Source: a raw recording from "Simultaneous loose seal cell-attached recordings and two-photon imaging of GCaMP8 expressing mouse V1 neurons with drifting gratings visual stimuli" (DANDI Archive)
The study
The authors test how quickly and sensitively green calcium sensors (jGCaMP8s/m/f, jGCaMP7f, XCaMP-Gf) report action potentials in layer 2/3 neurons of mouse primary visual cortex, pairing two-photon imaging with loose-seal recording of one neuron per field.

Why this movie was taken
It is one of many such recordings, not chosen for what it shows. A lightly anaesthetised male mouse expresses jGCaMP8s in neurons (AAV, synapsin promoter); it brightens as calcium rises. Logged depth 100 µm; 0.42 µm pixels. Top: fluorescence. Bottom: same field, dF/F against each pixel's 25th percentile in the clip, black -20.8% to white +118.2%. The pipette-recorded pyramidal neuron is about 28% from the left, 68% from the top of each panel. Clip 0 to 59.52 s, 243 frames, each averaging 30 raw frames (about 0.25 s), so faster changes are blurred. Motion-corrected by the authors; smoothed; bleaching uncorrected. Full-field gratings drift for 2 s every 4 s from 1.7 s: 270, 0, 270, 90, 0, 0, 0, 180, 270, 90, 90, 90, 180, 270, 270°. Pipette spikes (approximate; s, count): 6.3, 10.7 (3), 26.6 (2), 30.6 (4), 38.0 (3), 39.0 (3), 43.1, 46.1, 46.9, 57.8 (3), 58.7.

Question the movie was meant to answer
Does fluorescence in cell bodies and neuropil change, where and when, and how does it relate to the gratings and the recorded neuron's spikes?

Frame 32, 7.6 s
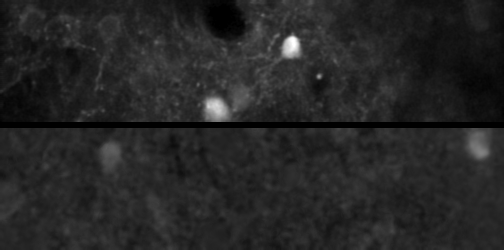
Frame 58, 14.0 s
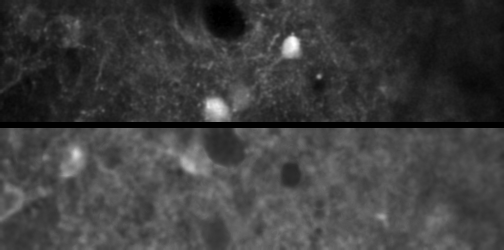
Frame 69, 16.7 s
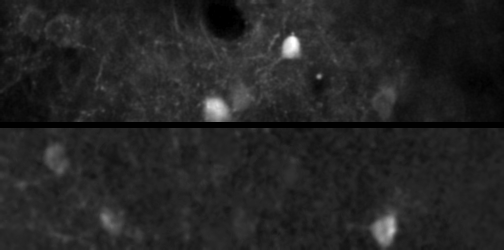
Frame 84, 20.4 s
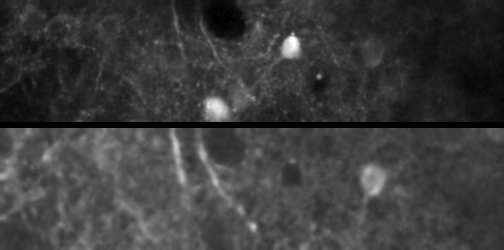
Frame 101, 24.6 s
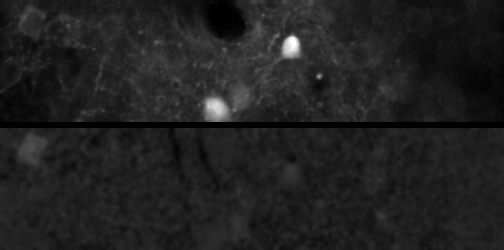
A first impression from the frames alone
One far-right soma lights in 0° and 180° trials but not visibly in 90°/270° trials: a candidate orientation-tuned cell. Seen: what appears to be the same soma is bright at 6.6-7.6 s (0°), from 30.5 s to a faint remnant at 33.0 s (180°), and at 50.9-51.6 s (180°). It is perhaps faint at 18.7 s (0°). I see no comparable flare in the shown 90° or 270° frames. The notes compared only its two 180° responses, but 0° and 180° share one grating orientation. Established: many mouse V1 layer 2/3 cells are orientation selective. Inference: this cell may prefer that orientation. It also stays lit through much of the grating while the neuropil collapses. It missed or responded weakly in some 0° trials, and trials are few.

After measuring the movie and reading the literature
Mouse visual neuron answers one grating orientation
In one minute of recording, one nerve cell at the edge of the image brightened above its surroundings in all six trials with gratings moving at 0° or 180° (strongly in three, weakly or briefly in three) and in none of nine trials with gratings turned by 90°, which is ordinary orientation tuning.

Neurons in mouse primary visual cortex commonly fire to bars or gratings of one orientation. The first reader suspected this of one cell body at the upper right edge. The pixels support it for that one cell, in this one minute.

First, what could not be tested. The clip holds four directions, so the true preferred orientation and tuning width are unknown. No more repeats of this cell were available, and its spikes were not recorded; firing is inferred from calcium.

Measured against surrounding neuropil, the cell rose in six of six trials with gratings along the 0°/180° axis and in none of nine at 90°/270°. Peaks were 44, 27, 10 and 14 points for 0°, and 60 and 48 for 180°; the largest orthogonal value was 7. Only one of 5,005 label assignments gives so large a difference. Drawing the outline from one response and testing the remaining trials gave the same separation, as did plain disks and the fluorescence panel, which uses no baseline division. Allowing for choice among 46 sites leaves p = 0.007, and no other site separates fully. Averaging thirty raw frames blurs timing but treats all trials alike, so it could not create the difference; taking a one-minute excerpt could exaggerate how stable the tuning is.

Some measurements go the other way. Without neuropil correction the cell's area also brightens in orthogonal trials, up to 73%. At correction weights 0.7 and 0.8 one 90° trial exceeds the two weakest 0° trials. The 21.7 s trial is faint, the 26.7 s image matches the strong outline less well (0.86, against 0.96 to 0.99), so a second overlapping structure is not excluded for the faint responses. A small bump appears in one 270° trial. The label-shift test cannot go below one in fifteen.

Both 180° responses exceed all 0° ones, but two against four trials is a one-in-fifteen event. The decline over three successive 0° trials may be adaptation or anaesthetic state. Neither is claimed.

The cell itself was not looked for successfully elsewhere, but strong orientation-dependent cells appear in two of five other movies. The source paper maps layer 2/3 cells by preferred orientation with this sensor, though in the passages I read its loose-seal analysis kept only the recorded neuron. Other work agrees that such tuning is common in superficial mouse visual cortex, and that anaesthesia spares orientation selectivity while weakening direction selectivity. Nothing is new in kind: this is textbook tuning in one unreported neighbour.

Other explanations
1. Neuropil contamination: about 1%. The ring reached 47-56% in 90°/270° trials at 13.7, 33.7, 41.7 and 57.7 s with no matching local signal.
2. Coincident spontaneous bursts or state: about 2%. 6 of 6 against 0 of 9 and family-wise p = 0.007, but the label-shift test cannot go below 1/15.
3. Two overlapping cells or processes: about 3% for the strong responses (correlation 0.96-0.99). Not excluded for the faint ones (0.86 with 1.8 px offset; 0.60 map correlation).
4. Direction preference for 180°: both 180° peaks (60, 48) exceed all four 0° peaks, but 2 against 4 trials gives 1 in 15. Cannot tell.
5. Adaptation: three successive 0° trials gave 27, 10, 14 after 44 for an isolated one. One sequence; cannot be separated from state.
6. Averaging, excerpting, baseline or display: about 1%. Thirty-frame averaging blurs time but is identical for every trial; the per-pixel baseline is constant over the clip, and the top panel, without it, gives the same separation. The one-minute excerpt does limit generality: other minutes could weaken the tuning.
7. Motion, clipping, repeated frames: no support.

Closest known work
PMC10060165 (passages opened) is nearest: same area, layer, sensor and gratings, tuned cells mapped and OSI plotted. Differs: 30 Hz population data, eight directions, five trials; not this cell. What is left as new: only the unreported tuning of this single neighbour, nothing new in kind.
PMC7092962 (passages opened): mouse V1 tuning by depth with 16 directions; mean OSI 0.36 in superficial layer 2/3 (1 minus circular variance, not comparable with my four-direction ratio); stronger responders more selective. Differs in dye (OGB-1) and sample.
PMC4338011 (passages opened): isoflurane leaves orientation selectivity unaffected and lowers direction selectivity. Consistent with a cell answering both directions; differs in dye and design.
PMC5039332 and PMC6448874 (abstracts only): two-photon orientation tuning in mouse V1; not opened.

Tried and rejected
- Uncorrected soma trace: mixes in stimulus-evoked neuropil, up to 73% in a 90° trial.
- Three ring widths and four neuropil weights: selectivity stable (ratio 0.84 to 1.0 at weights 0.7-1.0), complete separation only at 1.0 or in dF/F difference.
- ROI drawn from the same responses as the cause of the separation: rejected by held-out and fixed-disk ROIs.
- Choice of the best of many sites as the cause: rejected, family-wise p = 0.007.
- Direction preference for 180°: not supported with 2 against 4 trials.
- Counting all uncorrected p<0.05 sites as tuned cells: rejected.
- Motion, bleaching, repeated frames, clipping: no effect found.
- Full-session traces and oblique directions: not available in the clip.

